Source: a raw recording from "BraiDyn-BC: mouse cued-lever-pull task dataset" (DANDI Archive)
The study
25 water-restricted, head-fixed mice learned over 15 sessions to pull a lever with the right forelimb within 1 s of a tone and hold it for water, during wide-field cortical calcium imaging.

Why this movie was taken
It is one of many recordings in a collection relating cortex-wide activity to movement and learning; nobody chose it for what it shows. Male VGluT1-Cre::Ai162 mouse VG1-GC#105, awake, training day 11. GCaMP6s in excitatory neurons reports population calcium, not single cells, through intact skull. Olfactory bulbs top, visual cortex bottom, left hemisphere left. Left panel: blue-excited fluorescence, fixed contrast. Right panel: blue minus violet dF/F against each pixel's 25th percentile in the clip, -5.4% (black) to +27.0% (white); some blood-flow signal remains on vessels. Excerpt 0 to 59.4 s, 199 frames, 9 raw frames averaged each (about 0.3 s), so faster changes are blurred. Motion-corrected by the authors; no bleaching correction stated; spatial scale not recorded. Tones (0.2 s): successful pull 12.2 s (water 12.6 s); too-short pulls 32.5, 38.0 s; missed 3.8, 8.0, 18.4, 27.9, 49.2, 53.5, 58.8 s. Lever pulls and licks also occur at other times.

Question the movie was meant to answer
How, if at all, does activity across the dorsal cortex vary with tones, lever pulls, licking, water and body movement?

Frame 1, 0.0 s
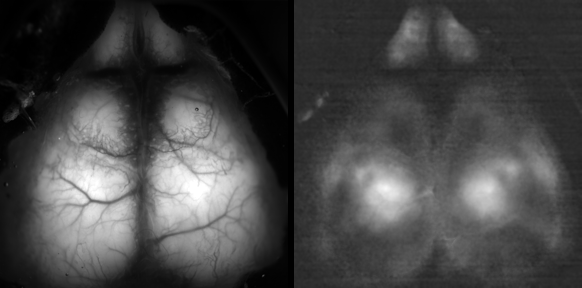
The dorsal cortex of an awake, head-fixed mouse is seen through intact skull, with both hemispheres and the olfactory bulbs in view. VGluT1-expressing excitatory neurons carry GCaMP6s, whose fluorescence rises when spiking and synaptic input let calcium into the cells; each pixel pools many somata, dendrites and axons. From other work, frontal motor areas help plan and drive the forelimb and tongue, the somatosensory areas behind them receive touch and body-position signals, and visual and retrosplenial cortex lie further back. The callosum links the hemispheres, and arousal and movement shift activity broadly. By day 11 the mouse has had much practice linking tone, pull and water, so the recording can test which areas follow each event.

The cortex is already active, though the first tone in the clip is 3.8 s away. Calcium is high in two nearly mirror-image patches in mid-posterior cortex, probably limb and trunk somatosensory cortex, with weaker arms reaching forward and sideways, perhaps toward forelimb and face areas. Frontal motor and visual cortex are nearer baseline, and the bulbs are moderately raised. The mouse is moving: the sensors record a lever pull and tongue contacts from the first moment. The pattern therefore probably reflects input from limbs, trunk and face during an action that began before the clip. The thin midline streaks follow vessels and probably reflect residual blood flow.

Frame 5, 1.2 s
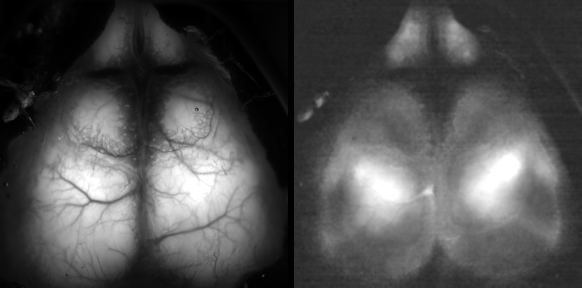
A stronger surge builds on the activity already present, while the mouse licks. The tone at 3.8 s cannot be driving it, but one sounded before the clip could be, because a pull (0–0.2 s) and lick contacts (0–1.2 s) were under way when recording began. Calcium holds level at 0.3 s. It then climbs from 0.6 s and spreads from the paired mid-posterior patches forward and outward, so that by 1.2 s each hemisphere carries one oblique band. The forward end, probably forelimb somatosensory cortex next to the hindlimb area, rises most and is strongest in the right hemisphere. Because limb input crosses, the left forelimb may be more engaged than the lever-pulling right one, though a posture shift or stepping-like movement of several limbs fits equally well.

Frontal motor cortex and much of the remaining cortex rise weakly on both sides, consistent with licking plus a broad movement or arousal signal. A lateral zone behind the band, perhaps whisker cortex, stays comparatively low, so the strong response remains regional. GCaMP6s decays slowly, so overlapping bursts probably add together here.

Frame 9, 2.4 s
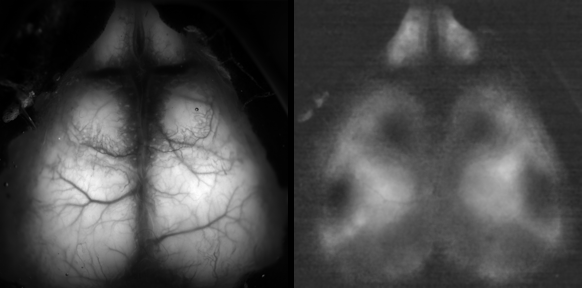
The movement-related burst is ending: lick contacts stopped at 1.2 s, excitatory firing in limb somatosensory cortex has probably slackened, and calcium is being pumped out of the cells. The paired bands stay strong to 1.8 s, then fade steadily to 2.4 s, a pace that fits GCaMP6s decay after input weakens. The fading is uneven. The putative forelimb focus in the right hemisphere outlasts its left counterpart, staying strong until 2.1 s, so left-limb input may have continued slightly longer.

Other areas follow different courses. A medial frontal motor patch on each side and the lateral, probably whisker, zone fall below their surroundings, most deeply on the left for the lateral zone. Local inhibition or loss of excitatory drive could explain this, though imperfectly corrected blood-volume changes could add to it. A strip behind the whisker zone reaches its peak only at 1.8 s and then fades more slowly than limb cortex, while the bulbs stay raised. Activity is thus redistributing as well as fading, with no tone in this interval.

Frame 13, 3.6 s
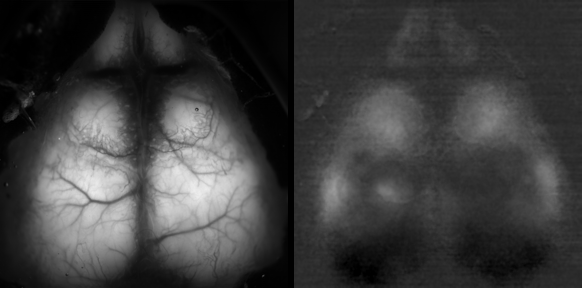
The first movement-related burst has ended, and a new bilateral pattern begins in areas that had been quiet. Limb somatosensory cortex fades nearly to baseline by 3.3 s, consistent with weakened firing and calcium clearance, and the bulbs decline too. One small focus persists in the left hemisphere, probably hindlimb or trunk cortex, suggesting lingering input from the right side of the body.

By 3.6 s, frontal motor patches and the lateral, probably whisker, zones rise together in both hemispheres within about one frame, largely where calcium was low at 2.4 s. The rise accompanies the start of licking, whose first contact falls at 3.8 s within this averaging window; tongue and jaw movement must begin slightly before contact, and whisking may join it. The 3.8 s tone is unlikely to explain it: the window includes at most the tone's first moments, too little for so large a GCaMP6s rise, and the lick comes together with the tone rather than after a reaction time.

Posterior, probably visual, cortex meanwhile sinks below its own baseline from 3.0 s, reflecting reduced excitatory activity or residual blood-volume change.

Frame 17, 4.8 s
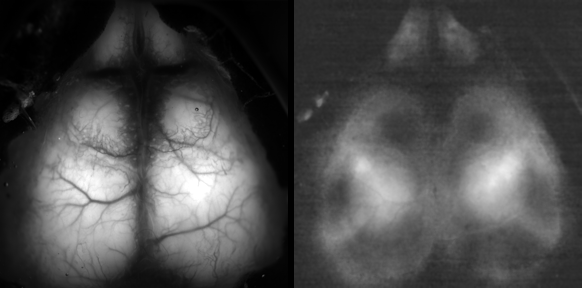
Limb somatosensory cortex fires strongly again in both hemispheres, just after the 3.8 s tone and a short run of lick contacts (3.8–4.2 s). The lingering left focus, probably hindlimb or trunk, strengthens first at 3.9 s. A putative forelimb focus joins it by 4.2 s, and both oblique bands are strong by 4.5 s, the right having caught up and become the broader and stronger. The mouse missed this tone and did not pull, so neither a pull nor water is needed for the response. The nearly identical pattern at 1.2 s also accompanied licking, so licking with the limb and postural movement around it is the likelier driver; the tone may still have helped trigger that behavior.

The frontal-whisker activity spreads across much of the cortex at 3.9 s, then gives way: medial frontal patches and lateral zones drop below their surroundings by 4.8 s, as they did at 2.4 s. Posterior visual cortex recovers to or above baseline and the bulbs rise late, consistent with broader arousal. Brief vessel signals at 3.9–4.2 s probably reflect blood flow or slight brain motion.

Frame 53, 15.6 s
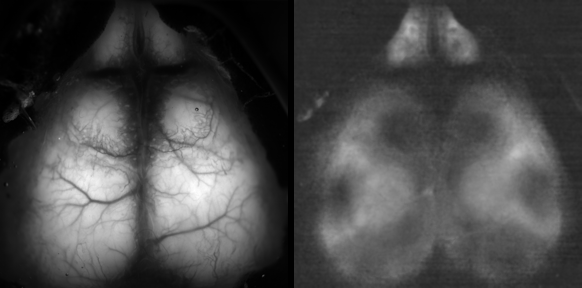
The cortex moves from near quiet into a strong response around the successful pull, much like those after missed tones. The missed 8.0 s tone caught a bout already starting: frontal motor cortex climbed from its 6.0 s trough to about 10% by 7.5 s, with the body almost still and no lick or pull, and limb cortex followed once licking began at 8.0 s. By 11.4 s limb somatosensory cortex has sunk below baseline on both sides. Frontal motor patches again rise first, modestly, by 11.7 s; that start precedes the 12.2 s tone, so it is anticipatory or spontaneous rather than evoked.

The mouse then pulls (12.3–12.7 s) and licks (12.3–14.0 s). By 12.6 s, as water arrives, calcium rises across most of the cortex, visual cortex least, then concentrates in limb somatosensory cortex by 13.2 s while medial frontal patches dip. The left putative forelimb area responds broadly, as a right-forelimb pull predicts, but the right hemisphere's strong, more medial focus suggests wider body movement. Limb activity peaks near 14.4 s and stays strong to 15.3 s, outlasting the earlier bouts much as the licking and body movement did, then begins to fade, leaving lateral arms around low, probably whisker, zones.

The bulbs keep rising late, perhaps with sniffing or arousal. Midline vessel signals peaking near 12.9 s probably reflect blood flow or brain motion.

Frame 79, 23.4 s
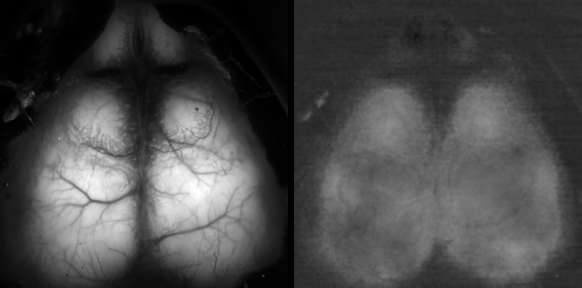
The cortex completes another movement-related cycle and ends nearly opposite to its 15.6 s state: frontal motor patches are now raised, while limb somatosensory cortex and the bulbs have fallen. The missed 18.4 s tone did not start this bout. Lick contacts began at 18.0 s, and frontal and limb calcium were already rising together then. Limb activity peaks near 20.4 s with an intense left hindlimb or trunk focus and a right forelimb focus. The lever was pulled at 19.6–19.9 and 20.2 s, outside the response window, so right-forelimb effort and the posture supporting it probably feed the strong left response. Visual cortex joins more strongly than in the earlier bouts, also more on the left, perhaps with arousal.

The bulbs rise by 19.2 s and decline with the bout, consistent with sniffing or arousal. Calcium then drops quickly across the cortex from 21.0 to 22.2 s, frontal areas going lowest first, suggesting a widespread loss of excitatory drive, perhaps exaggerated by delayed blood-volume changes. From 22.5 to 22.8 s, frontal and probable whisker zones rise together while limb cortex dips, then activity becomes broad and moderate. No tone accompanies this switch; it leads a self-initiated pull and licking (from 23.3 s) by several tenths of a second, as movement preparation or whisking would.

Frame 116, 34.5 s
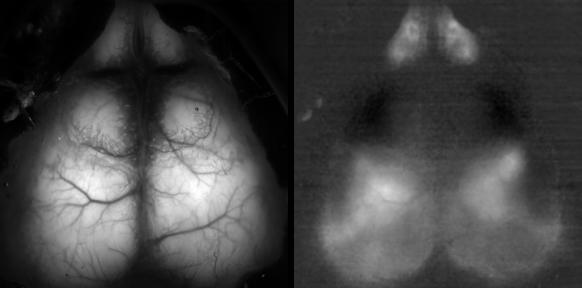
The cortex runs through two more full cycles and begins another, this last around a pull that was too short to earn water. The first accompanies the self-initiated pull and licking (23.3–24.2 s): limb cortex becomes strongly active with no tone, more on the right. After the missed 27.9 s tone and licking from 28.1 s, limb somatosensory cortex peaks near 29.1 s, and it and the bulbs are still active at 29.7 s. Calcium then drains in order: frontal areas lowest by 30.3–30.9 s, visual cortex by 31.5 s, limb cortex by 32.1 s. That staggered trough suggests excitatory drive is lost at different times across areas, though delayed blood-volume changes could deepen it.

Just after the 32.5 s tone, frontal, probable whisker and posterior midline (retrosplenial) cortex rise sharply while limb cortex stays low; a brief pull and licking start within that frame, at 32.8 s. By 33.3 s both limb areas show focal peaks within a broad rise. By 34.5 s, after a second brief pull at 34.2 s, the left hindlimb or trunk focus is strongest, the bulbs are raised and lateral frontal cortex, perhaps orofacial motor, is suppressed. Because this sequence resembles the successful trial, water is evidently not needed for it; movement and arousal probably drive most of it, with tone, pull and licking inseparable here.

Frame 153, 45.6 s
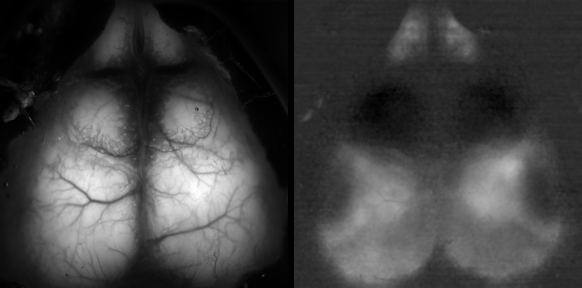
The cortex completes the same cycle with no tone: the last came at 38.0 s and the next is at 49.2 s. The mouse pulled the lever briefly at 43.6 s and licked from 43.7 to 44.3 s, so self-initiated action is enough to accompany it. Before the 38.0 s tone, frontal motor cortex had also been raised from about 36.3 s, with the body nearly still and no lick or pull; limb cortex surged only once the mouse pulled and licked at 38.2 s.

Calcium drains from limb somatosensory cortex by 42.0 s, while frontal motor cortex, already past its trough, recovers first. By 43.2 s frontal cortex and, weakly, the right probable whisker zone are raised while limb cortex and the bulbs remain low; both whisker zones join at 43.5 s. That lead precedes the pull by about 0.5 s or more and would fit movement preparation or whisking, but cannot show that frontal firing drives limb cortex.

Within 0.6 s, excitation becomes nearly cortex-wide, then narrows to limb cortex, peaking near 45.0 s at the right hemisphere's putative forelimb focus. This suggests left-forelimb involvement rather than a purely right-limb pull. The bulbs again rise late. By 45.6 s frontal cortex is suppressed and limb cortex fading, close to the 40.8 s state. Vessel signals near 44.1 s probably reflect blood flow or brain motion.

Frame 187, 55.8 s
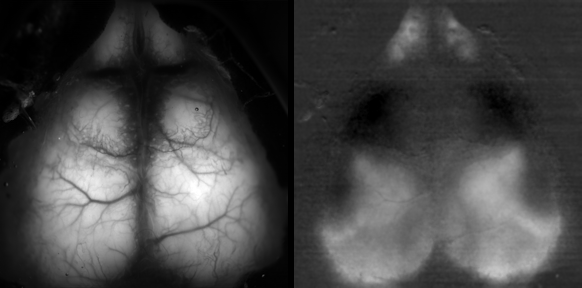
The cortex runs the same cycle around two more missed tones. After the 49.2 s tone and licking from 49.6 s, probable whisker cortex responds strongly at 49.5–49.8 s, especially on the left, and limb cortex peaks near 50.7 s. Before that, a weaker limb rise near 47.4 s came with body movement but no tone, lick or pull, so licking is not essential.

The bout then drains quickly, from strong limb and bulb activity at 51.0 s, through frontal suppression, to near or below baseline across the cortex by 52.2 s. A small, brief rise at 52.8 s, mainly frontal, partly falls back before the 53.5 s tone: anterior frontal cortex and a right, probably whisker, focus stay modestly raised at 53.4 s while limb and especially visual cortex are low. The frontal area was thus already partly active, but the main surge starts only from 53.7 s, around the tone and the licking at 53.8 s, so the tone may have triggered or timed it. Calcium rises cortex-wide by 54.0 s and concentrates in limb cortex by 55.2 s, strongest at a right hindlimb or trunk focus, hinting at left-body involvement even around a brief lever pull at 55.0 s; the bulbs again follow late.

By 55.8 s the state resembles 45.6 s, but frontal suppression lies more laterally, perhaps toward orofacial motor cortex, and posterior visual cortex is more active. The cycle therefore recurs with regional variation, plausibly reflecting different movements or arousal.

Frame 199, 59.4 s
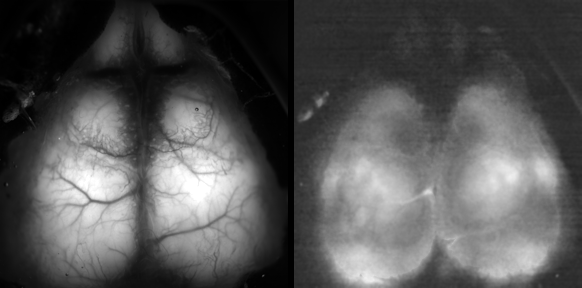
The cortex begins its last cycle of the clip, and recovery again starts before the cue, this time the missed 58.8 s tone. Limb somatosensory cortex and the bulbs drain quickly by 57.0 s, and limb cortex reaches its trough near 57.6 s, deepest on the left. By 58.2 s frontal motor, posterior midline (probably retrosplenial) and visual cortex have risen, before any recorded lick, while limb cortex and the bulbs stay low.

Visual cortex joins this early phase, whereas before the 53.5 s tone it was low. Visual cortex is therefore not tied to one fixed sequence; arousal or a different movement may recruit it variably.

Excitation is cortex-wide by 58.8 s, as licking begins at 58.9 s, then concentrates in limb cortex at 59.4 s, strongest on the right, with a separate lateral focus that may be face or secondary somatosensory cortex. Medial frontal patches ease from their peak but stay raised. The bulbs are still near baseline, as expected from their usual lag of about 1 s after licking starts. Across the clip, limb cortex follows every licking bout and rises and falls with the measured body movement, whether the tone was answered, missed or absent, so movement is the better predictor. Sharp vessel signals warn that blood flow or brain motion contributes.

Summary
GCaMP6s in VGluT1-expressing neurons reports population calcium, which rises with spiking and excitatory input and decays over hundreds of milliseconds. Activity came in repeated bouts, mostly 4–6 s apart, in both hemispheres. Frontal motor cortex, often with probable whisker cortex, usually recovered first while limb somatosensory cortex was low (3.6, 7.5, 22.8, 43.2 s; frontal with visual cortex at 58.2 s). Calcium then rose almost cortex-wide and concentrated in limb cortex as medial frontal cortex weakened (4.8, 13.2, 45.0–45.6 s). The olfactory bulbs rose late, and calcium then drained, sometimes below baseline (32.1, 52.2 s). The dominant limb focus and the involvement of visual and whisker cortex varied. Strong limb activity accompanied every licking bout and tracked body movement, so it probably reflects touch and body-position input plus a movement-linked state change; arousal itself was not measured.

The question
Activity varied most clearly with behavior. All 13 licking bouts came with strong limb activity, which reached half its rise about 0.2 s after the first contact. Averaged over 2 s, limb and retrosplenial calcium followed the load sensor closely (r about 0.9), frontal cortex weakly (about 0.2–0.3). Licking began within about 0.4 s of nine tones and before the tenth (18.4 s), so the association with tones is confounded with licking. Bouts of similar size came with self-initiated pulls and licking at 23.3 and 43.6 s; a weaker limb rise at 47.4 s came with body movement but no lick or pull. In this mouse on day 15, a missed tone with no licking brought no limb rise. In another mouse at rest, limb cortex also followed movement (r about 0.7), with no tones or water and almost no licking. Tones are therefore unnecessary, though they may trigger or time behavior. The successful pull resembled the other trials in pattern and peak; its bout was long (about 3.3 s), but so were its licking and movement, and the missed 18.4 s trial was as long. One reward cannot isolate a water response. Pull and licking usually overlap, and 0.3 s averaging blurs them further.

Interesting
1. Frontal cortex recovers before limb cortex, by roughly 0.3–1.2 s, with or without tones, and can do so while the body is almost still (6–8, 36–38, 42–43.5 s). This could reflect movement preparation, whisking or an arousal rhythm. I am fairly confident of the order, but not its cause. Aligning unaveraged data to video, lever and pupil, then silencing frontal cortex, would test it.

2. Medial frontal cortex falls below baseline while limb cortex remains active (45.6 s). Local inhibition or lost thalamic drive could produce this, but imperfect blood-volume correction is a serious alternative: blood flow alone can mimic behavior-linked activity, differently across areas [PMC12119086], and in a much dimmer day 9 recording of this mouse the limb signal ran opposite to movement. The decrease in signal is clear; neural suppression is only moderately likely. Electrode recordings or two-photon imaging of excitatory and inhibitory cells, with a calcium-insensitive control, would separate these.

3. The bulbs rise about 1 s after licking begins, later than limb cortex, and often stay active as limb cortex fades (15.6 s); at 59.4 s the clip ends before they would be expected to rise. Sniffing or arousal-related input could recruit mitral and tufted cells after movement starts; in awake mice sniff timing predicts much of their odor-evoked population activity [PMC3610170]. I am fairly sure of the delay and unsure of the cause. Nasal airflow recording, with a calcium-insensitive fluorophore as a blood-flow control, would test this.

